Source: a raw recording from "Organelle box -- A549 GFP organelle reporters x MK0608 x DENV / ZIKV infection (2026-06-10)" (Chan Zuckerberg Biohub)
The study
Live human A549 lung adenocarcinoma cells carry a GFP organelle marker and an mCherry virus reporter. They are filmed with or without dengue or Zika virus, and with MK-0608, a blocker of viral genome replication, or its solvent DMSO.

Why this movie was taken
It is one field of the uninfected, DMSO-only control (well 011), for comparison with infected and drug-treated wells. Top left: GFP-SEC61B (endoplasmic reticulum), a maximum projection that may not span the cells' whole depth. Top right: label-free phase, one plane. Bottom left: mCherry pAL40, a dengue infection sensor; from general knowledge, not the record, such sensors are anchored in the endoplasmic reticulum and enter the nucleus once cut by viral protease. Bottom right: merge, GFP green, mCherry magenta. Spinning-disk confocal, 0.352 µm per pixel. Only 4 frames, at 0, 6, 12 and 18 h after the first, so cells can move, divide or detach unseen. Fluorescence has gamma 0.7 and fixed contrast; the brightest parts can saturate. Bleaching, drift and focus are uncorrected. Fields of one well may overlap.

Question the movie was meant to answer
Without virus or drug, how do the cells, the endoplasmic reticulum marker and the sensor's distribution look over 18 h, and does anything change?

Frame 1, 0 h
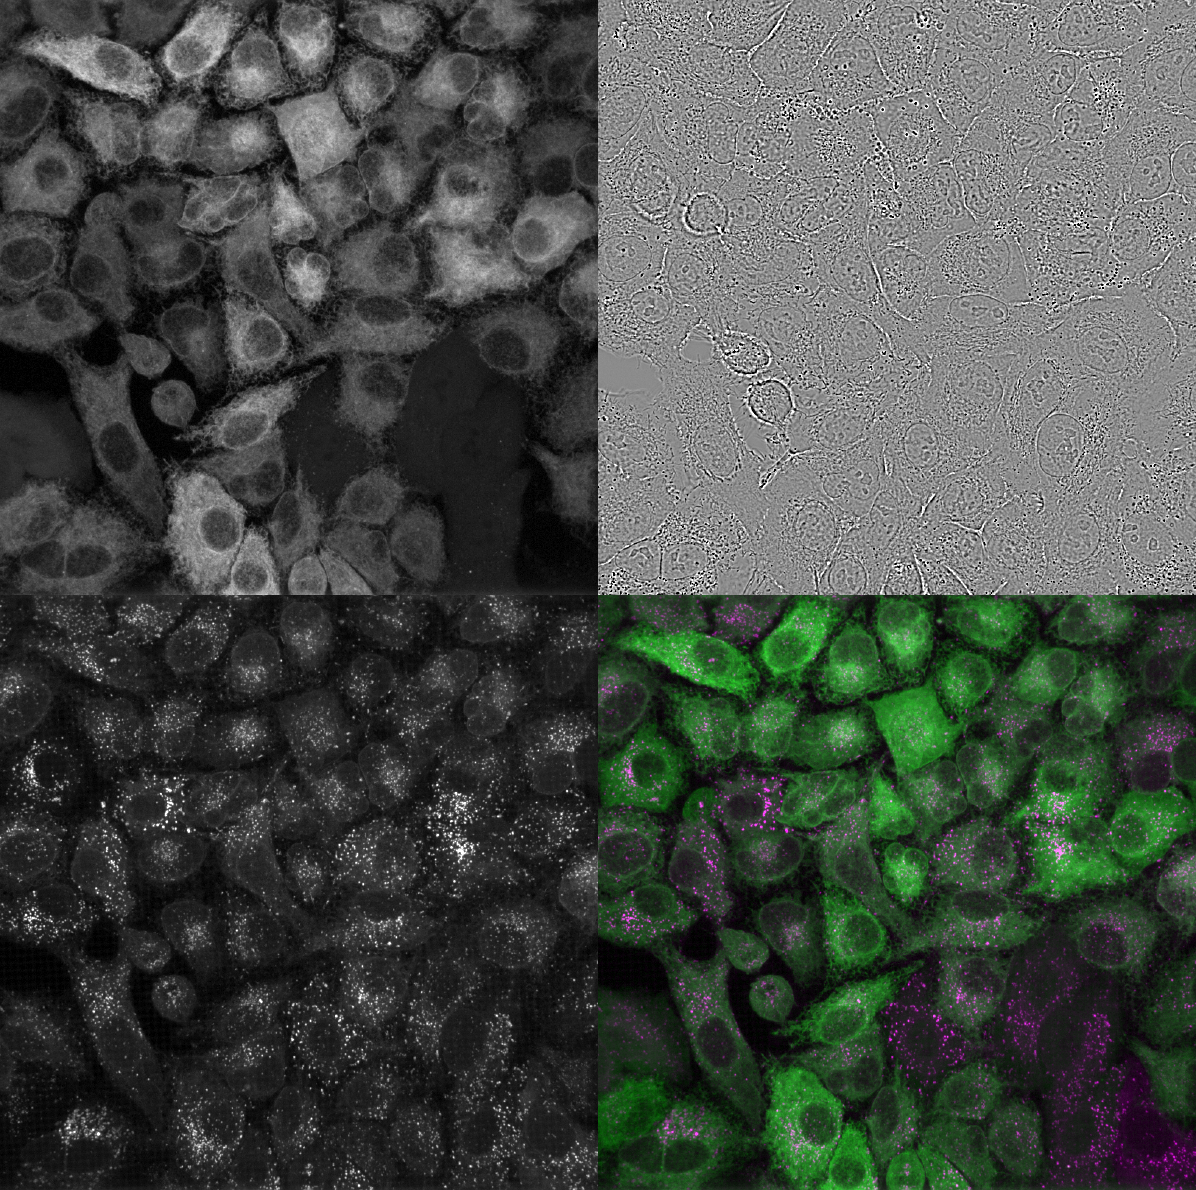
These A549 cells form a crowded epithelial sheet, nearly continuous except for bare ground, about 2% of the field, mostly beside two small rounded cells. SEC61B belongs to the channel that feeds new proteins into the endoplasmic reticulum (ER), so its GFP tag traces that membrane: dense around the nucleus, a lacy network toward the cell edge, and a rim where the ER continues as the nuclear envelope. Cells differ greatly in GFP-SEC61B. Some in the lower part of the field have almost none, yet phase and sensor puncta show that cells are there, so low GFP need not mean bare ground or lost ER.

In other work, a sensor of this type stays tethered to the ER until dengue protease frees its fluorescent part to enter the nucleus (PMC9640912). With no virus or drug here, the well tests whether the sensor stays uncut and the ER keeps its form over 18 h.

At the start, nuclei are dimmer for the sensor than the ER-rich cytoplasm beside them, about 0.7 times as bright, as expected without cleavage. They are not empty: most are brighter than the thin cell edge, from ER above and below the nucleus or a little free mCherry. The sensor is not a plain ER pattern, however: faint cytoplasmic and nuclear-rim signal accompanies many bright puncta, often clustered beside the nucleus. These are probably lysosomes holding degradation-resistant mCherry, or sensor aggregates. Several nuclei are lobed. The rounded pair could be recent daughters or poorly attached cells; one frame cannot tell.

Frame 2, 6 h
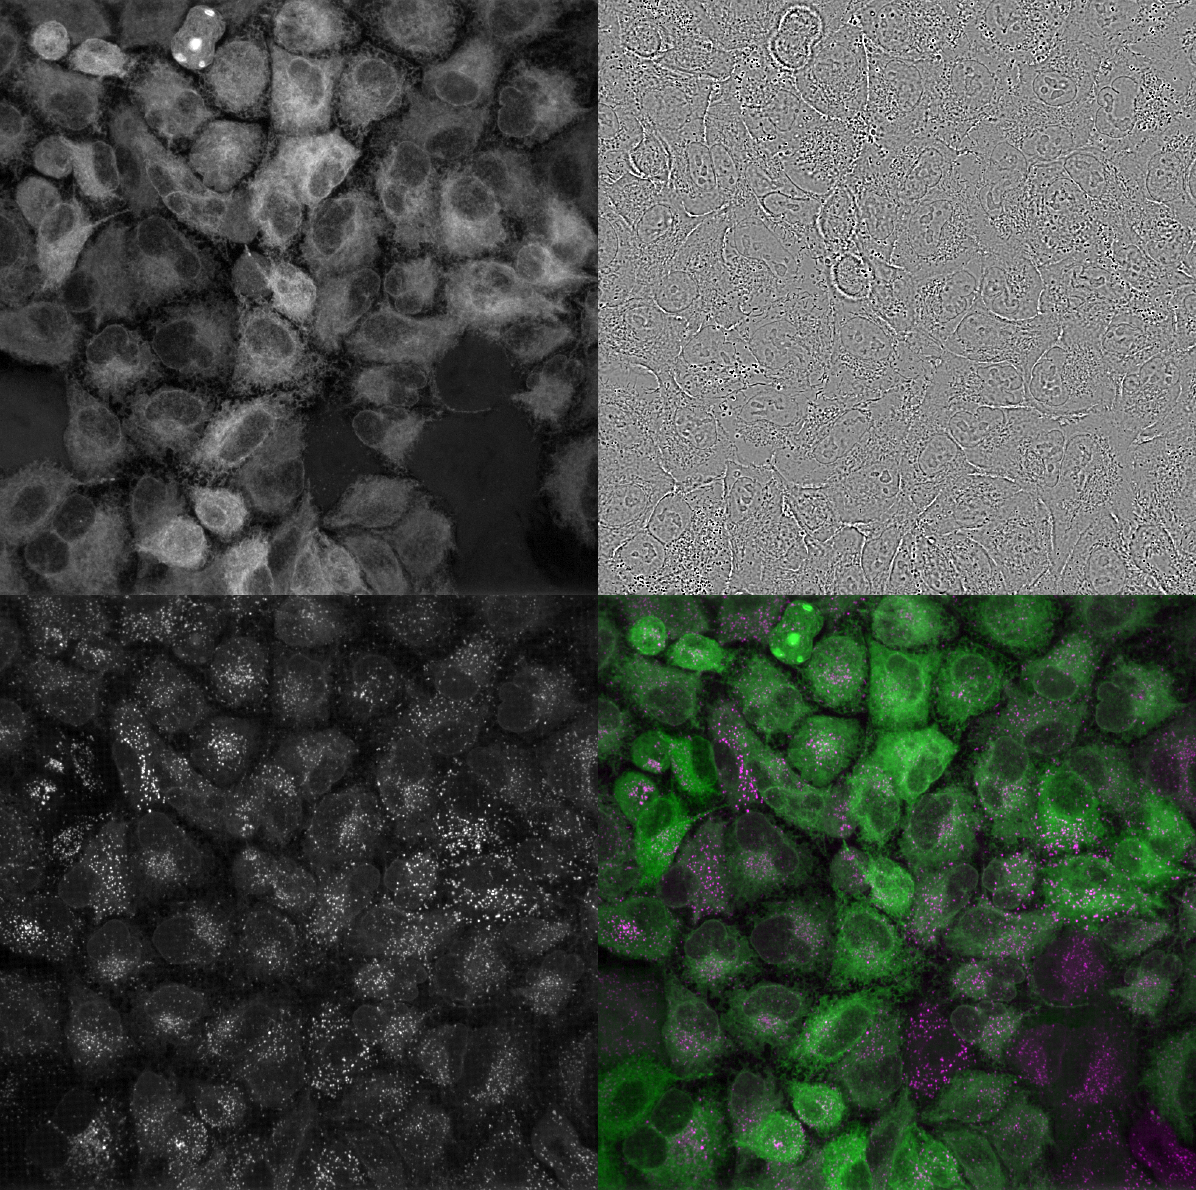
The sheet is turning over and closing up: cells have moved, and probably divided, while the ER and the sensor keep the same organisation. Bare ground has fallen from about 2% of the field to about 0.1%, and the gap beside the small rounded pair is now occupied by spread cells with clear nuclear rims. The pair is gone from that spot and has probably flattened or moved, though six hours is too long to follow each cell.

At the upper edge, a rounded cell is pinched in the middle, as in cytokinesis, with four intense GFP-SEC61B patches. The sensor is also slightly raised in these patches, so they may be heaps of ER membrane; elsewhere, overexpressed ER membrane proteins can drive such stacks (PMC8430881). The patches themselves therefore prove neither division nor death, and the cell's fate is open. Small compact pairs nearby and mid-sheet may be recent daughters.

Nuclei remain dimmer for the sensor than the ER-rich cytoplasm and no brighter than before, so there is no clear sign of cleavage. Puncta persist, but one dense cluster right of centre is more scattered, consistent with moving vesicles or changed cell shape. Low-GFP cells persist, fitting stable differences in marker expression.

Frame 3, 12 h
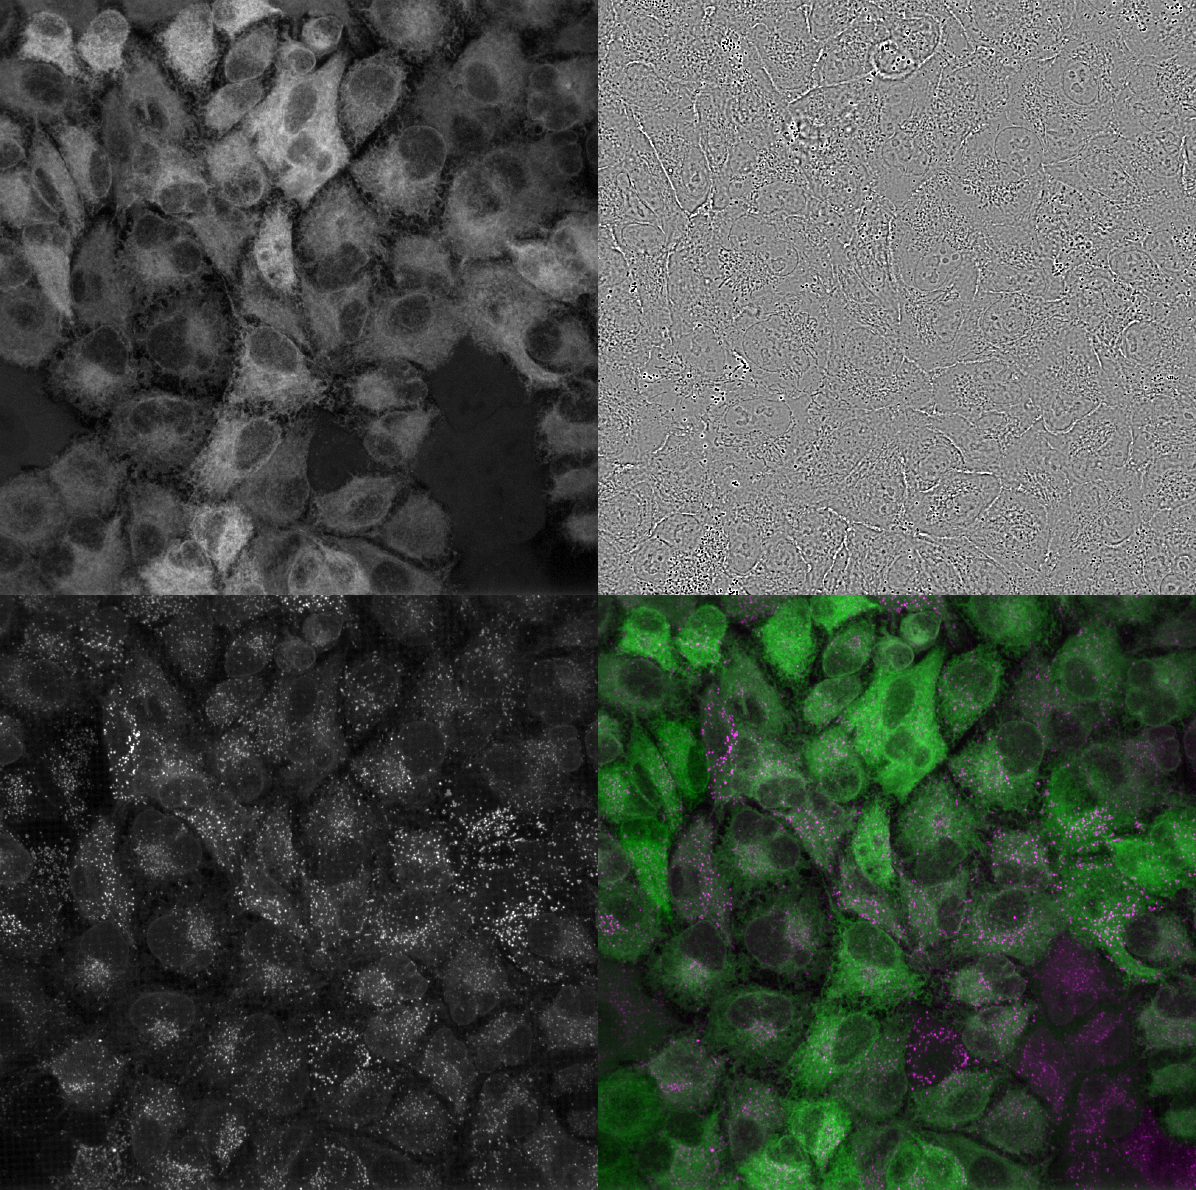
The sheet keeps rearranging while the ER and the uncut sensor hold their normal state. At the upper edge, the pinched cell and its intense GFP-SEC61B patches are gone, and spread, strongly GFP-positive cells with no such patches lie nearby. They could be its daughters, with ER redispersed after division, but a dying cell could also have detached unseen. Beside them sits a new pair of small rounded cells with sharp GFP rims, possibly recent daughters. Just below, two bright cells that stood apart at 6 h now press together, so their ER looks continuous around several nuclear profiles. Their nuclei differ clearly in sensor level, which favours contact or overlap of two cells over fusion.

Nuclei keep the same faint sensor level and stay dimmer than the ER-rich cytoplasm, so nothing suggests cleavage. In a low-GFP cell in the lower half, puncta that lay loosely around the nucleus at 6 h now ring it more tightly as neighbours narrow the cell's visible footprint. This is probably vesicles crowding with the change in cell shape. Neighbouring low-GFP cells stay dim in GFP-SEC61B, again pointing to lasting expression differences rather than ER loss.

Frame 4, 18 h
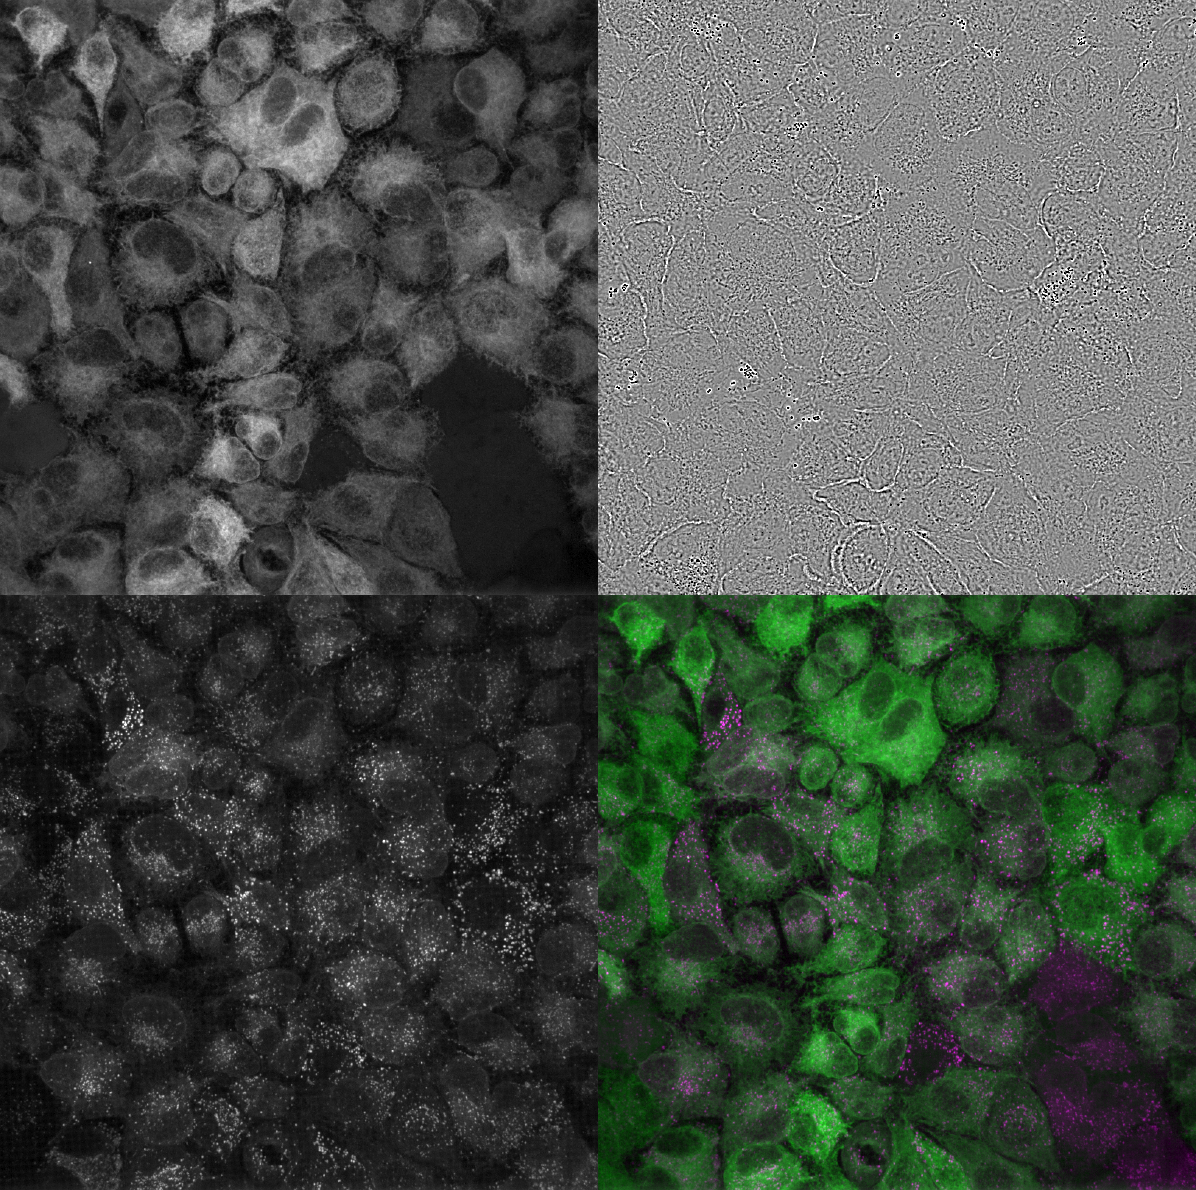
The uninfected sheet is still proliferating, with ER and sensor organisation unchanged overall. Where one large cell lay left of centre at 12 h, two matching smaller cells now face each other across a narrow gap, with sensor puncta beside each nucleus: probably daughters. Other compact pairs suggest further divisions. A rounded cell at the lower edge has both ER and sensor pushed out of a dark central zone, as expected around mitotic chromosomes, although early death could also round it up.

The bright area below the upper edge holds two nuclei in what looks like one cytoplasm in the ER channel, but it is most likely two cells. A cell border runs between the nuclei in phase, and one cell carries clearly more diffuse sensor and a brighter nuclear rim than the other. Neighbours in close contact, each rich in GFP-SEC61B, thus mimic a binucleate cell.

Puncta have rearranged, and right of centre they now partly surround a nucleus. Nuclei still hold only faint sensor, mostly below the ER-rich cytoplasm, and the low-GFP cells persist. Normal turnover, division and uneven marker expression thus form the baseline for infected wells, with no clear sensor cleavage or ER collapse over 18 h.

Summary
Uninfected A549 cells keep a working epithelial sheet by moving, spreading and dividing while their ER is continually reshaped. GFP-SEC61B traces this membrane from the nuclear envelope through dense perinuclear ER to a lacy edge network, and it keeps that form throughout. At 0 h about 2% of the field was bare, mostly beside two rounded cells; by 6 h spread cells had filled nearly all of it. At 6 h a pinched cell at the upper edge, probably in cytokinesis, carried intense SEC61B patches; by 12 h it was gone, and whether it divided or died is unknown. Two bright cells, apart at 6 h, pressed together by 12 h and still had a border between them at 18 h. By 18 h two matching cells, probably daughters, lay where one large cell had been left of centre, and a cell at the lower edge had rounded up as in mitosis. The sensor, which in other work enters the nucleus after viral protease cuts it (PMC9640912), showed no build-up there: nuclei kept a faint signal, about 0.7 times that of the ER-rich cytoplasm. Its puncta shifted and regrouped, probably as vesicles moved and cells changed shape.

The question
Without virus or drug, the sheet turns over, but ER and sensor keep their basic distribution. All four frames show reticular ER and nuclear rims in most cells, nuclei with faint sensor, and cytoplasmic puncta. Changes are local: gap closure (0 to 6 h), the pinched cell (6 h), likely daughters (18 h) and rearranged puncta. The field's median sensor signal stayed level, while its brightest puncta dimmed by about a quarter, which bleaching, focus or dispersal could explain. The movie answers the distribution part clearly for this field. It answers partly whether anything changes, because six-hour gaps hide individual fates. One infected field of the same set, at the same contrast, shows what cleavage looks like: by 12 to 18 h most nuclei fill brightly with sensor, the cytoplasm loses its diffuse signal, and ER gathers into dense masses beside many nuclei. None of this happens here, but one field per condition cannot give rates.

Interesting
First, neighbouring low-GFP cells persist from 0 to 18 h yet contain sensor puncta. They could be a clone that silenced or lost the SEC61B tag. The persistence is clear, the cause a guess. Sorting and regrowing low-GFP cells, then checking the tagged gene and endogenous SEC61B, would test it.

Second, the sensor forms puncta, often beside the nucleus, that the lacy ER does not match. In the infected field puncta remain after the diffuse sensor has moved to nuclei, so they are probably not ordinary ER-tethered sensor. mCherry keeps its fluorescence in lysosomes (PMC3931630), so they may be lysosomes holding degraded sensor; aggregates or natural lysosomal fluorescence are possible. The mismatch is clear, the identity only probable. LAMP1 or LysoTracker co-imaging, bafilomycin to block lysosomal acidification, and cells without sensor could distinguish them.

Third, uninfected nuclei are not empty of sensor: most are brighter than the thin cell edge, and their level barely changes over 18 h. ER above and below the nucleus, or a little free mCherry, could give this; the signal is clear, the source a guess. It sets the floor for detecting early infection. Thin optical sections and a sensor with its cut site mutated would separate the two.

